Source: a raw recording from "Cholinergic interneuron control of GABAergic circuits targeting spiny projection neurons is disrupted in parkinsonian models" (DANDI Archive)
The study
The authors ask how striatal cholinergic interneurons act, through acetylcholine, on GABAergic interneurons that regulate spiny projection neurons, and compare healthy mice with Parkinson's disease models. They use brain-slice experiments and simulations.

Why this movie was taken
It is one of many repeated trials measuring electrically evoked acetylcholine release in control and model mice; it was not chosen for what it shows. This is a control mouse (male C57BL/6; mouse 2, slice 1, field 1, trial 1), in a live 280 µm sagittal slice of striatum. Two-photon imaging (920 nm) shows GRAB-ACh3.0, a membrane sensor that brightens when it binds extracellular acetylcholine. Left: fluorescence, fixed contrast. Right: dF/F against the 3 s before the pulse, from -20% (black) to +150% (white). The disc is 50 µm across; black corners and central dot are unscanned. The clip runs 0 to 10.12 s, 198 frames, about 51 ms apart. One electrical pulse is logged at 4.95 s, from a bipolar electrode outside the field. The caption names no drug. Smoothing over 3 frames blurs timing by about a frame; spatial smoothing, stronger on the right, hides fine detail. Fine flicker is photon noise. Motion and bleaching are uncorrected. No cell or structure is labelled.

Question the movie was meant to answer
Does extracellular acetylcholine signal change around a single electrical pulse in control striatum, and if so when, where, how much and for how long?

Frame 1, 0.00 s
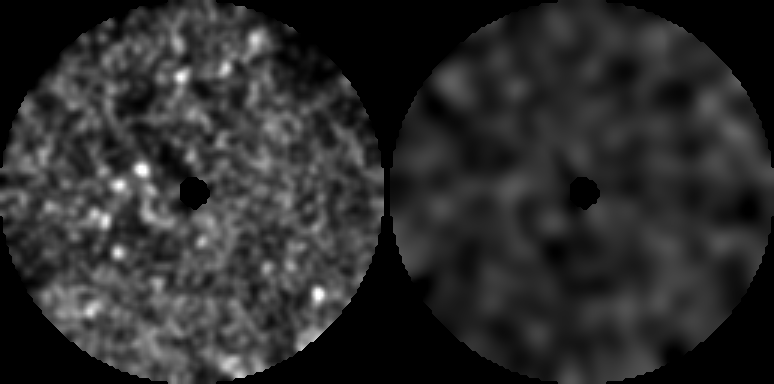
The sensor-bearing membranes of this striatal slice are reporting acetylcholine about five seconds before the pulse. Striatal acetylcholine comes mainly from cholinergic interneurons, which make up only a percent or two of the neurons but spread very dense axons. From other work, many keep firing on their own in slices, releasing transmitter from varicosities. Diffusion and acetylcholinesterase then clear it; in one model this is fast beside a release site but takes hundreds of milliseconds more than a few micrometres away [PMC8878708]. What escapes acts on nicotinic receptors, including those on GABAergic interneurons that inhibit spiny projection neurons, and on muscarinic receptors, some of which restrain further release.

GRAB-ACh3.0 sits on the outer membrane of expressing cells, so it shows where acetylcholine is detected, not which axon released it. Here it outlines a fine, crowded neuropil; the brightest puncta are probably membrane-rich processes or sensor aggregates, and the dark gaps may be somata, fibre bundles or places with little sensor. Neither can be identified.

Across the field the signal sits about 8% above the later reference level. The local patches riding on it are as likely photon noise as release. A general offset at the very start could be sensor or background not yet bleached by the laser, or a slightly higher tone. Resting dF/F cannot give the absolute acetylcholine level. The single pulse will test how much acetylcholine nearby cholinergic axons can release and how quickly it is cleared.

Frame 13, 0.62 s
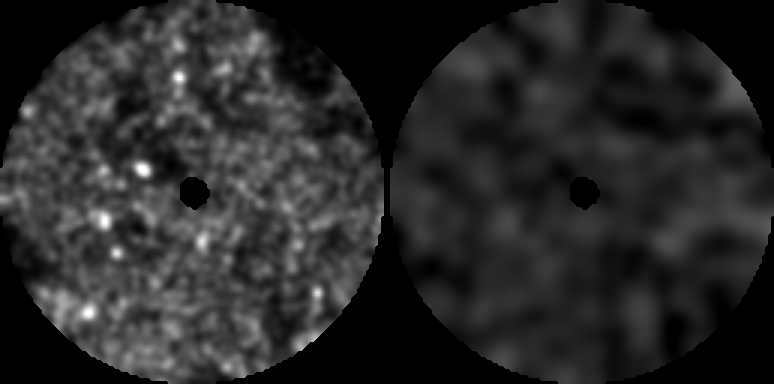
The membranes' signal slides down together over this first 0.6 s, from about 9% to 4% above the later reference, with no spontaneous release event standing out. The slide spans the whole field, and other control fields in this study also start a few percent high and settle within a second or two. Fast bleaching or settling at the start of illumination therefore explains it better than a falling acetylcholine tone, though tone cannot be excluded. Weak dF/F patches come and go at different places and neither persist nor spread, so they fit photon noise better than release from a fixed varicosity.

That does not mean the cholinergic axons are silent. These interneurons typically fire at 2 to 5 spikes per second [PMC8878708], so several could have fired here. If they fire out of step, their small releases would probably merge into a steady tone or stay below this noise.

The brightest puncta and the larger dark gaps recur in the same places, so they are real features of the tissue and sensor distribution, not flicker.

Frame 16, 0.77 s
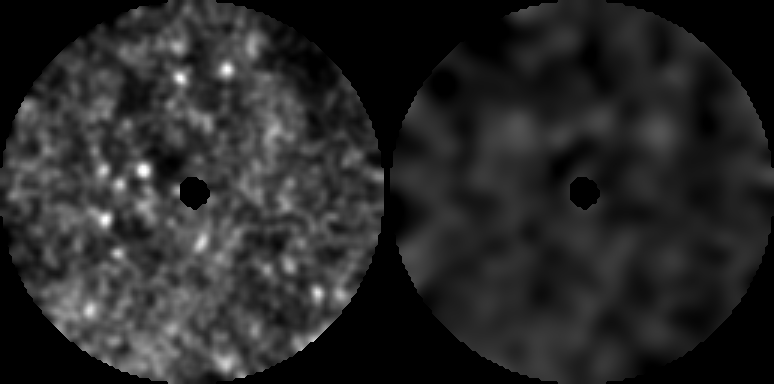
The striatal membranes show no release event that can be separated from noise in these 150 ms; the whole field only continues its early slide, to about 2.5% above the reference. One weak dF/F patch, in neuropil near the centre of the field, lingers over several frames while shifting shape, but it gets no stronger than patches elsewhere. The three-frame smoothing alone could stretch a chance burst of photons that long, so a small spontaneous release from a nearby cholinergic varicosity is possible but not shown.

One punctum becomes bright in the raw signal while its neighbours hold steady, with no matching dF/F rise spreading around it. A few extra photons or a slight focus shift at a sensor-rich spot would explain this better than acetylcholine, which should also reach sensor on the surrounding membranes. A synchronous burst among many cholinergic axons would probably lift much of the field together, and none does here.

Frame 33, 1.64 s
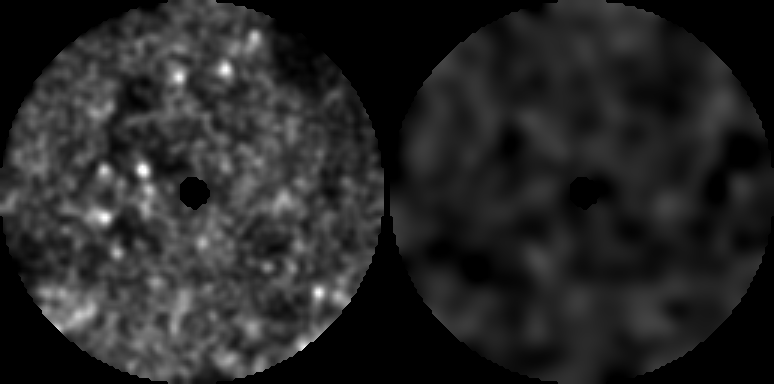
The striatal membranes report no release event in these 0.9 s, while the early field-wide slide levels off within 1% of the reference. The weak dF/F patch near the centre noted at 0.77 s has broken up within about 150 ms, and later patches appear elsewhere and fade as fast.

That behaviour argues for noise, but not absolutely. Local fluctuations here keep no memory beyond the roughly 0.1 s that frame blending imposes, as photon noise should. In other control fields of this study the evoked signal takes about 0.12 to 0.16 s to halve, so a sizeable release should fade in place over several frames. Small or rare releases could still be hidden.

At 2 to 5 spikes per second [PMC8878708], an active cholinergic interneuron would probably have fired more than once in this time. The lack of a field-wide rise suggests that the axons here are not firing together strongly enough to detect. The main sensor-rich puncta keep their places, so the tissue is steady as the 3 s reference period approaches.

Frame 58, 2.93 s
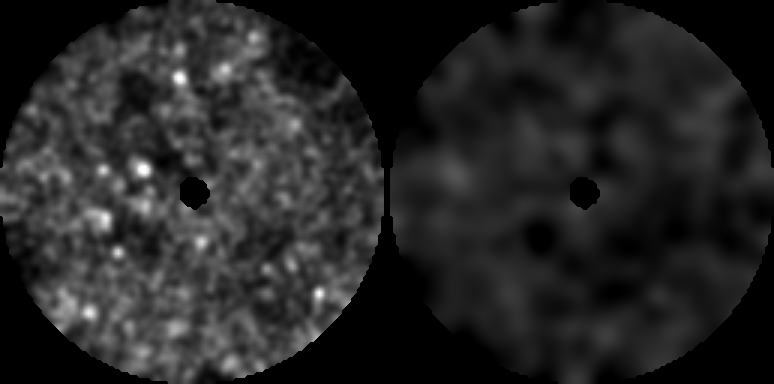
The striatal membranes still report resting acetylcholine through these 1.3 s, with no lasting local rise and no field-wide one. Weak dF/F patches appear in different parts of the neuropil and are gone or reshaped by the next view, about 0.2 s later, as blended photon noise would be, although a small release could also fade in that time. Individual sensor-rich puncta dim and recover without their surroundings following, so photon noise or slight focus shifts explain them better than release.

The 3 s reference period began at about 1.95 s, so dF/F must now average near zero by construction. The better evidence for stability is that the raw field signal stays within about 3% with no lasting trend here. In another control field of this study a spontaneous field-wide rise of about 9% stands out clearly before the pulse; nothing that large occurs here. Any ongoing release by cholinergic axons is probably balanced by diffusion and acetylcholinesterase. That tone could be holding muscarinic autoreceptors partly active and so limiting what the pulse can release, but this recording cannot measure it.

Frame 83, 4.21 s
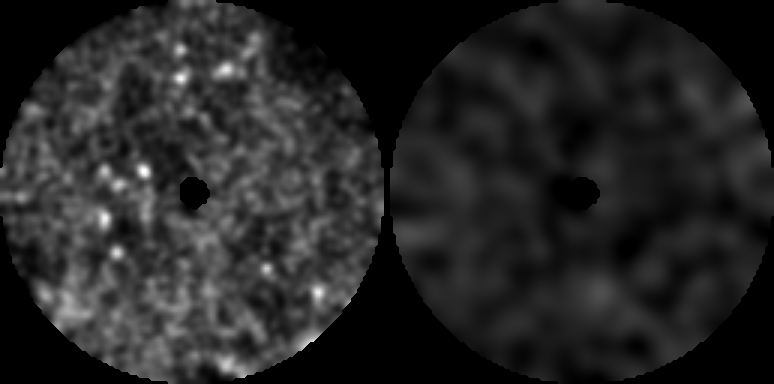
The striatal membranes still report resting acetylcholine through these 1.3 s, with no release event visible less than a second before the pulse. The strongest dF/F patch, at the rim of the field at 3.80 s, is gone 0.2 s later, and no patch survives much longer than frame blending would carry a burst of noise. The map is somewhat noisier at the rim, which makes chance patches likelier there. The main sensor-rich puncta keep their places, so the same membranes should be sampled before and after the pulse.

This quiet matters for the terminals. Synchronous acetylcholine release is thought to depress the release that follows, partly through muscarinic autoreceptors. No such large release has appeared here since the recording began, so the cholinergic axons are probably not in that depressed state, although unsynchronised firing below the noise could still be using some of their release capacity.

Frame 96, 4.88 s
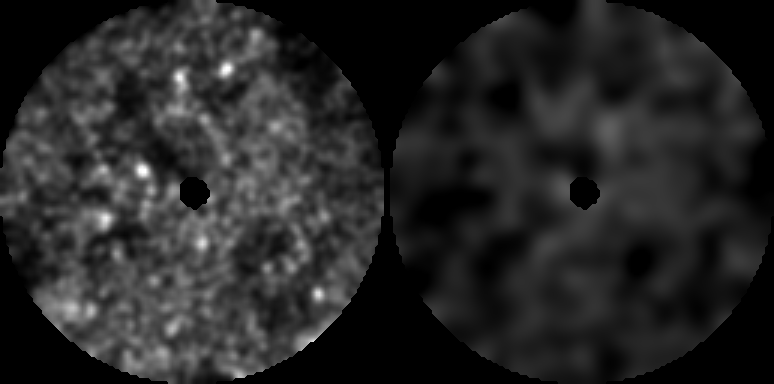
The striatal membranes report resting acetylcholine until the eve of the pulse, with no clear release event in these 0.7 s; the whole field has drifted about 1 to 3% below its reference, probably by slow bleaching. A compact dF/F patch near the rim at 4.67 s is gone 0.1 s later, so noise or a small release are both possible.

At 4.88 s the neuropil around the centre lifts together, by about 7% within the inner part of the field, while the outer part stays slightly below baseline. That contrast is several times larger than in any earlier view, so it is unlikely to be noise. The same inner lift accompanies this moment in three other control fields, so it is probably the first evoked signal blended in from the next frame, whose scan seems to reach the centre last. It is not evidence of release before stimulation, nor of release beginning at the centre.

If the pulse works, it should depolarise cholinergic axons directly, opening calcium channels at many varicosities almost together. That synchrony, missing so far, could briefly outpace acetylcholinesterase and diffusion.

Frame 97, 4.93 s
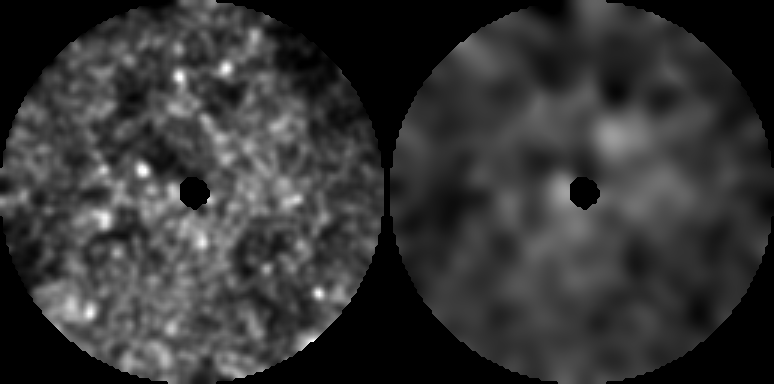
The striatal membranes are now reporting the first acetylcholine released by the pulse. dF/F has risen across the whole field, to about 18% on average, and the neuropil between the puncta is brighter in the raw signal. Earlier noise patches came with dips elsewhere, but here the background lifts. The label precedes the 4.95 s pulse, but blending with the next frame and scan time can place evoked signal here, so this is not evidence of release before stimulation.

The rise is uneven: about 35% near the centre and only about 12% in the outer field. Three other control fields show the same centre-first pattern, so it probably reflects a scan that samples the centre last within each frame, not acetylcholine spreading outward. Allowing for that, the data fit an axonal volley reaching many varicosities within milliseconds, with calcium entry triggering release close to most sensor-bearing membranes.

Two patches, above and beside the centre, reach roughly twice the level of their surroundings, and they sit within the lift at 4.88 s. Scan order brings the whole inner field forward but would not single out these two, so they could mark denser release or better-placed sensor, or noise riding on the general rise.

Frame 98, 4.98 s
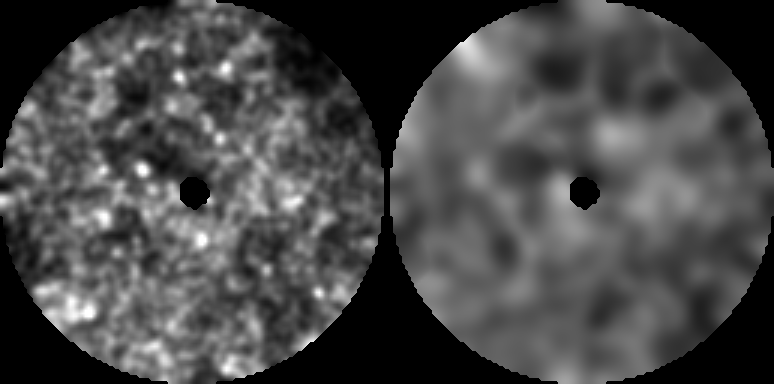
The pulse has now clearly released acetylcholine: the sensor-bearing membranes across the field go on brightening, from about 18% to 41% dF/F on average within 51 ms. This strengthening favours release over noise. The outer neuropil has caught up, at roughly 36 to 41% against about 50% near the centre, which is what a centre-last scan of one synchronous rise would give. Most of the response therefore appears within a single frame at any one place, as expected if many cholinergic varicosities fire together.

The continued climb need not mean continued release. The sensor needs time to respond, so it may still be catching up with a burst that is already being cleared; frame blending also stretches the rise.

The patches above and beside the centre persist, but neighbouring views share raw frames, so this is weak evidence for denser release. The strongest spot, at the rim, and the small low-dF/F pockets cannot yet be separated from noise or uneven sensor.

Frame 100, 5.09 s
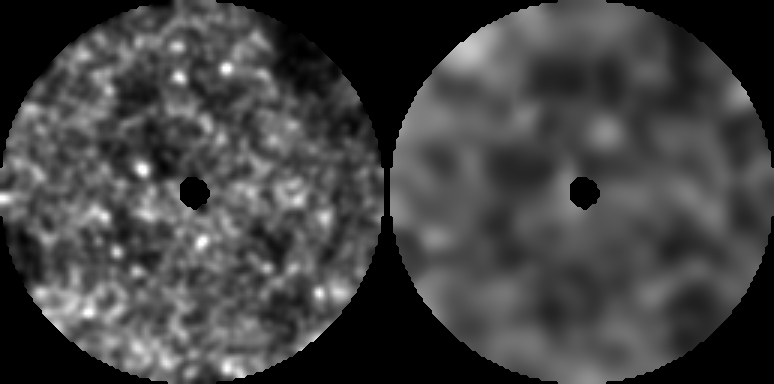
Sensor-bound acetylcholine now peaks and turns: the field climbs a little further, from 41% at 4.98 s to about 45% dF/F at 5.03 s, then falls to about 34% at 5.09 s. The neuropil dims in the raw signal too, so the peak came within about 0.1 s of the pulse, and clearance is now winning over release. The inner field turned about one frame before the outer field, again as a centre-last scan would make it.

One brief volley followed by diffusion and hydrolysis fits this early turn better than prolonged release. Free acetylcholine probably fell sooner, since bound sensor lags behind it.

The patches above and beside the centre remain nearly twice as high as their surroundings, now in frames sharing no raw data with 4.93 s, and the rim spot persists. Local differences in release or in usable sensor are therefore more plausible than noise. A low-dF/F pocket left of the centre lies over one of the brightest puncta, which itself hardly brightened even in the raw signal. Such a punctum is probably an aggregate or autofluorescent material, not surface sensor facing released acetylcholine, and its steady light dilutes the dF/F around it.

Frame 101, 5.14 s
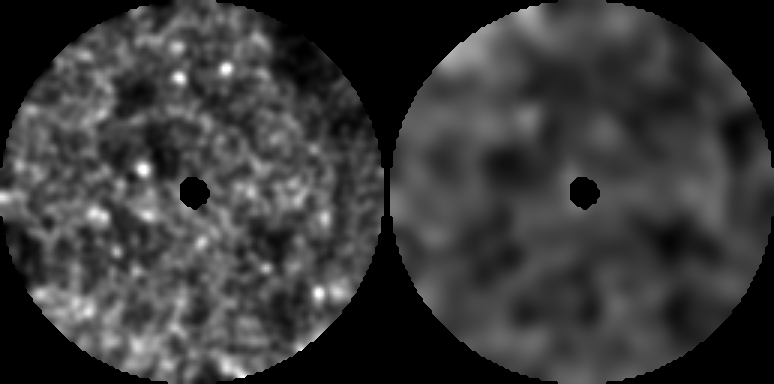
Acetylcholine clearance continues to outpace release: sensor-bound transmitter falls again across the field, from about 34% to 23% dF/F, still well above the pre-pulse level. This third view in a steady decline makes the turn at 5.09 s more secure. About half the peak signal has gone within roughly 0.11 s of the peak, which leaves little room for sustained release after the volley. Diffusion and hydrolysis by acetylcholinesterase probably drive the fall, with the sensor's own unbinding setting part of the pace. In other striatal slices, inhibiting the enzyme leaves the single-pulse peak almost unchanged but greatly prolongs the signal [PMC13449880].

So fast a fall means that the brief resting patches could not be rejected on duration alone, although noise remains likelier for most.

The patch above the centre has dimmed, but only in step with its surroundings, and it is still about 1.7 times as high. The pattern of stronger and weaker places also resembles that at 4.98 s, in frames sharing no raw data, so real local differences in release or sensor are likely. The rim spot persists. The low-dF/F pocket left of the centre has already fallen to baseline, around its poorly responding bright punctum.

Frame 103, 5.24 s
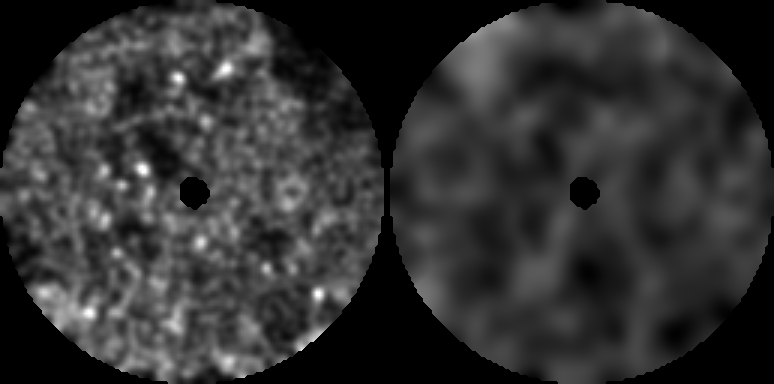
Clearance is now returning acetylcholine toward its resting level: sensor-bound transmitter falls from about 23% to 14% dF/F across the field, and the neuropil dims with it. The response therefore lost most of its height within 0.3 s of the pulse, with no second rise to suggest the cholinergic axons fired again together. Because bound sensor lags, free acetylcholine was probably gone earlier. Any fast nicotinic drive to GABAergic interneurons would then be brief, while muscarinic signalling could outlast it; neither is visible here.

The rim patch stays at roughly 50%, more than three times the field, and now reaches inward. That excess is many times the region's resting fluctuation, and the tissue as a whole has not shifted, so photon noise alone is unlikely. Denser release there, slower local clearance or a slight local movement could each produce it.

The low-dF/F pocket left of the centre is filling in from its dip to baseline as the surroundings come down to meet it. It lies over a bright, poorly responding punctum, so it probably marks light that does not report acetylcholine, not a place that acetylcholine fails to reach.

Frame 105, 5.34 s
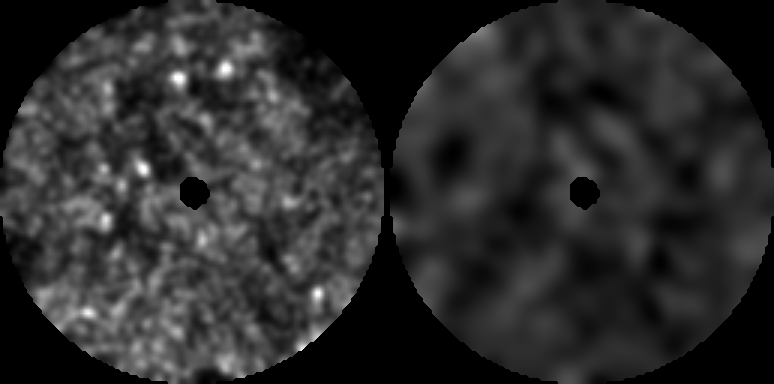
Clearance has brought sensor-bound acetylcholine almost back to rest: the field slips from about 14% to 7% dF/F, and the patches and dips are again about as large as before the pulse. The fall is slowing as it nears baseline, as expected when the burst has largely been cleared and the last bound sensor is letting go. About 0.4 s after the pulse, no second field-wide rise has appeared.

The rim patch also fades over these 0.1 s, from roughly 50% to 23%, leaving a remnant at the edge. It started about twice as high as the field and took about twice as long to halve, so a denser release there may have been followed by somewhat slower clearance. A single small region in one trial cannot establish either, and slight local movement remains possible.

What follows could bear on resting tone. If cholinergic interneurons now pause, or muscarinic autoreceptors restrain their terminals, dF/F could sink below baseline across the field. Only scattered dips appear so far, no different from noise.

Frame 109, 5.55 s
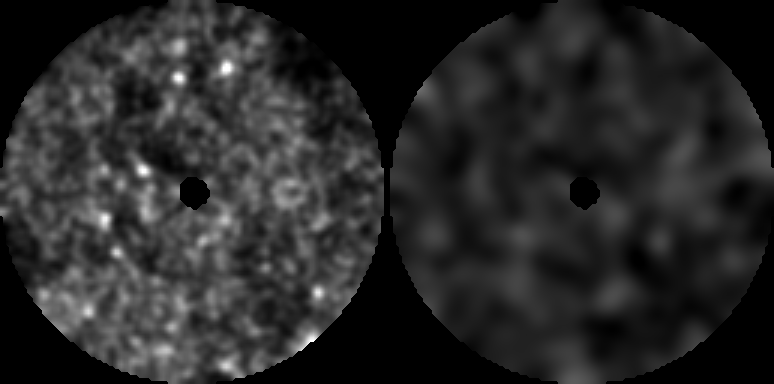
Clearance has almost finished: sensor-bound acetylcholine settles from about 7% to 3% dF/F. Because the field had drifted slightly below its reference before the pulse, this still leaves a tail of roughly a tenth of the peak, so most of the detectable response lasted about half a second. The remaining patches, including one above the centre that lasts about 0.1 s, shift and fade like those before stimulation. The rim remnant reaches the level of the field by about 5.50 s, so any slower clearance there was brief.

No field-wide dip below baseline has followed. That does not rule out a pause in cholinergic interneuron firing or autoreceptor restraint of their terminals: resting tone may be too low for its loss to show, or residual bound sensor may mask it. With acetylcholine back near rest, any lingering muscarinic effect would probably be carried by G-protein signalling inside cells, which this sensor cannot report.

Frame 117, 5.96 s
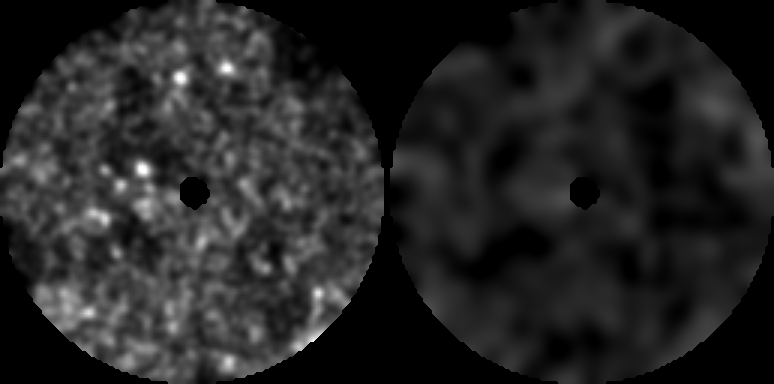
The striatal membranes are back to reporting roughly resting acetylcholine, and the cholinergic axons show no second synchronous release up to 1 s after the pulse. The small tail left at 5.55 s has gone by about 5.9 s, when dF/F returns to the level it held just before the pulse, about 1% below its reference. One volley followed by clearance accounts for the whole visible response.

At 5.91 and 5.96 s the low-dF/F pockets become broader and the neuropil looks slightly dimmer. A pause in cholinergic firing, or autoreceptor restraint of the terminals, could lower resting tone this way, but so could bleaching or slight focus drift. These two views also share raw frames, so an undershoot is not established; it would have to persist and then recover.

A weak patch near the rim has lasted about 0.2 s by 5.96 s, longer than most, yet it neither grows nor spreads. Local release is possible, but the noisier rim makes chance likelier. The dip just above the centre, over dim neuropil, is gone within about 0.15 s.

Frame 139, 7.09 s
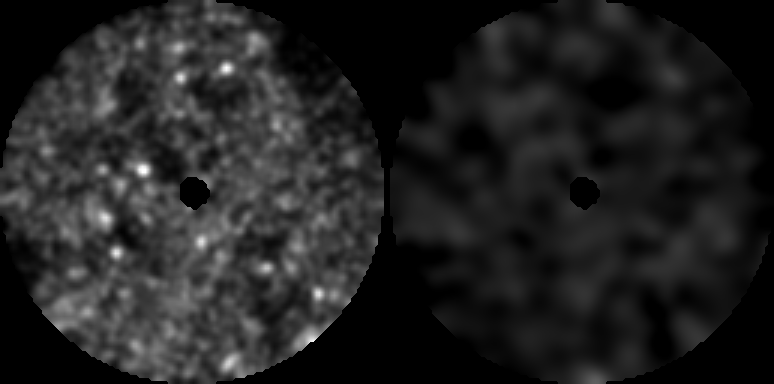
The striatal membranes go on reporting roughly resting acetylcholine, and no second synchronous release follows up to 2.1 s after the pulse. The broad low-dF/F pockets at 5.96 s have broken up by 6.16 s, but the field as a whole settles about 3 to 4% below its reference from 6.3 s, roughly 2% lower than just before the pulse. This continues the slow decline already under way before stimulation, so bleaching is the simplest explanation. Paused cholinergic firing or autoreceptor restraint could add to it but cannot be separated.

The weak rim patch is still present at 6.16 s and gone by 6.32 s. A small local release remains possible but unproven. Another patch, above the centre, appears at about 6.42 s, peaks near 6.52 s, fades, returns weakly as a band at 6.73 s and is gone by 6.88 s. It lies where the evoked rise was strongest in that part of the field, so it might mark a favoured release site or a sensor-rich process, but it is no stronger than the largest chance patches.

Recovery of this signal shows clearance, not readiness of the terminals. Release may stay depressed after the transmitter has gone, which only a second pulse could test.

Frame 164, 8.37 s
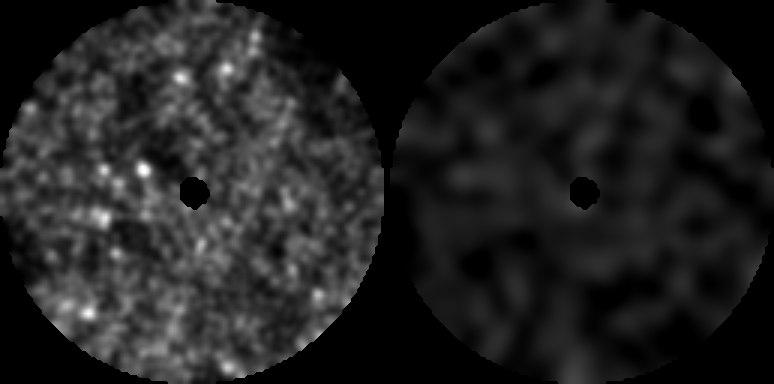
The striatal membranes go on reporting roughly resting acetylcholine, with no second field-wide release up to 3.4 s after the pulse. In other work, cholinergic interneurons can pause after strong synchronous activation and then rebound. A tightly synchronised rebound among these axons would probably lift the field as the pulse did, and none appears, although scattered resumption of firing could stay below the noise.

Local dF/F changes remain brief. A patch beside the centre at 7.29 s is gone by 7.50 s, and a dip next to the centre at 7.71 s has filled in by 7.96 s. A weak rise at one stretch of rim recurs, but noise or slight local drift could cause that. One punctum brightens by 8.37 s without a dF/F rise spreading around it, so release is unlikely to explain it.

The main sensor-rich puncta keep their places, and the field stays only about 3 to 4% below its reference. Slow bleaching of that size is far too small and too gradual to account for the fall after the peak.

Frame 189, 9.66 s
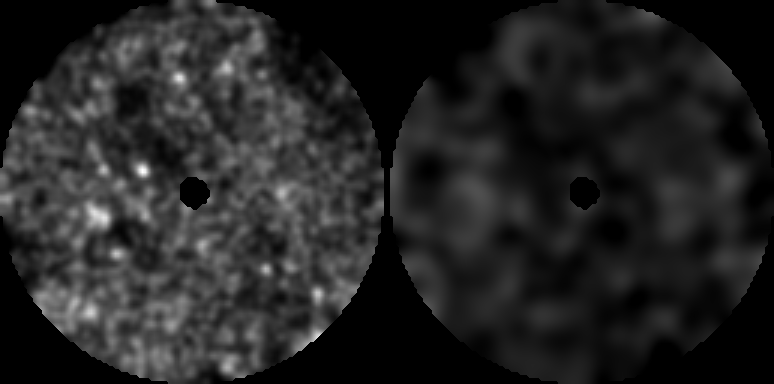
The striatal membranes go on reporting roughly resting acetylcholine, with no second field-wide release up to 4.7 s after the pulse. The evoked signal has therefore been over for nearly 4 s, with no clear late rebound. The field stays a few percent below its reference, which slow bleaching explains as well as a lower tone would. Cholinergic axons may be firing again out of step, with clearance keeping each small release below the noise.

One weak dF/F patch, left of the centre, is absent at 9.25 s but holds at roughly 20 to 25% from about 9.40 to 9.66 s, where a cluster of sensor-rich puncta also looks brighter. It outlasts frame blending and is the longest-held patch away from the rim, so a small local release is somewhat more plausible than for most patches. Even so, it barely exceeds the largest chance runs, and a slight focus shift would look similar. A fade in place would not settle it. A smaller patch above the centre also spans 9.25 to 9.45 s, then goes, showing that weak patches can recur for 0.2 s without growing.

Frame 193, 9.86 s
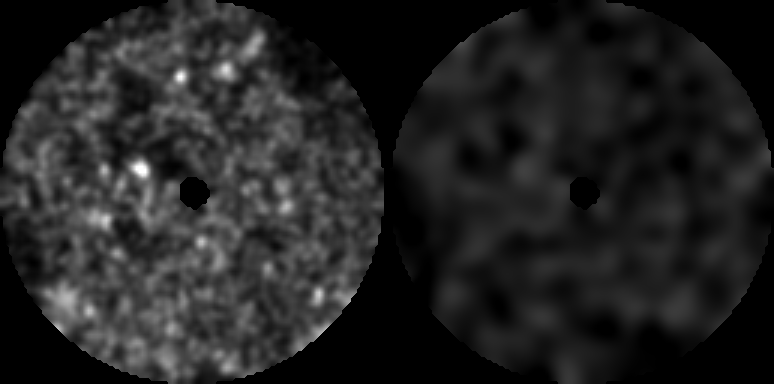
The striatal membranes still report roughly resting acetylcholine 4.9 s after the pulse, with no second field-wide release. Cholinergic axons firing out of step, with diffusion and acetylcholinesterase clearing each small release, would look like this, but so would near-silence.

The weak dF/F patch left of the centre halves by 9.71 s and has broken up by 9.76 s, as its cluster of sensor-rich puncta dims. The evoked signal halved in roughly 0.11 s, so this pace fits a small release being cleared. It fits noise or a slight focus shift equally well, and the patch never spread as it faded.

A bright punctum nearer the centre gains signal at 9.81 and 9.86 s, with a small dF/F rise over it. It had dimmed a few frames earlier and is only returning to its usual brightness, and it hardly responded to the pulse. The rise also stays confined to the punctum and the two views share raw frames, so slight movement or photon noise is likelier than acetylcholine, which should also reach neighbouring membranes.

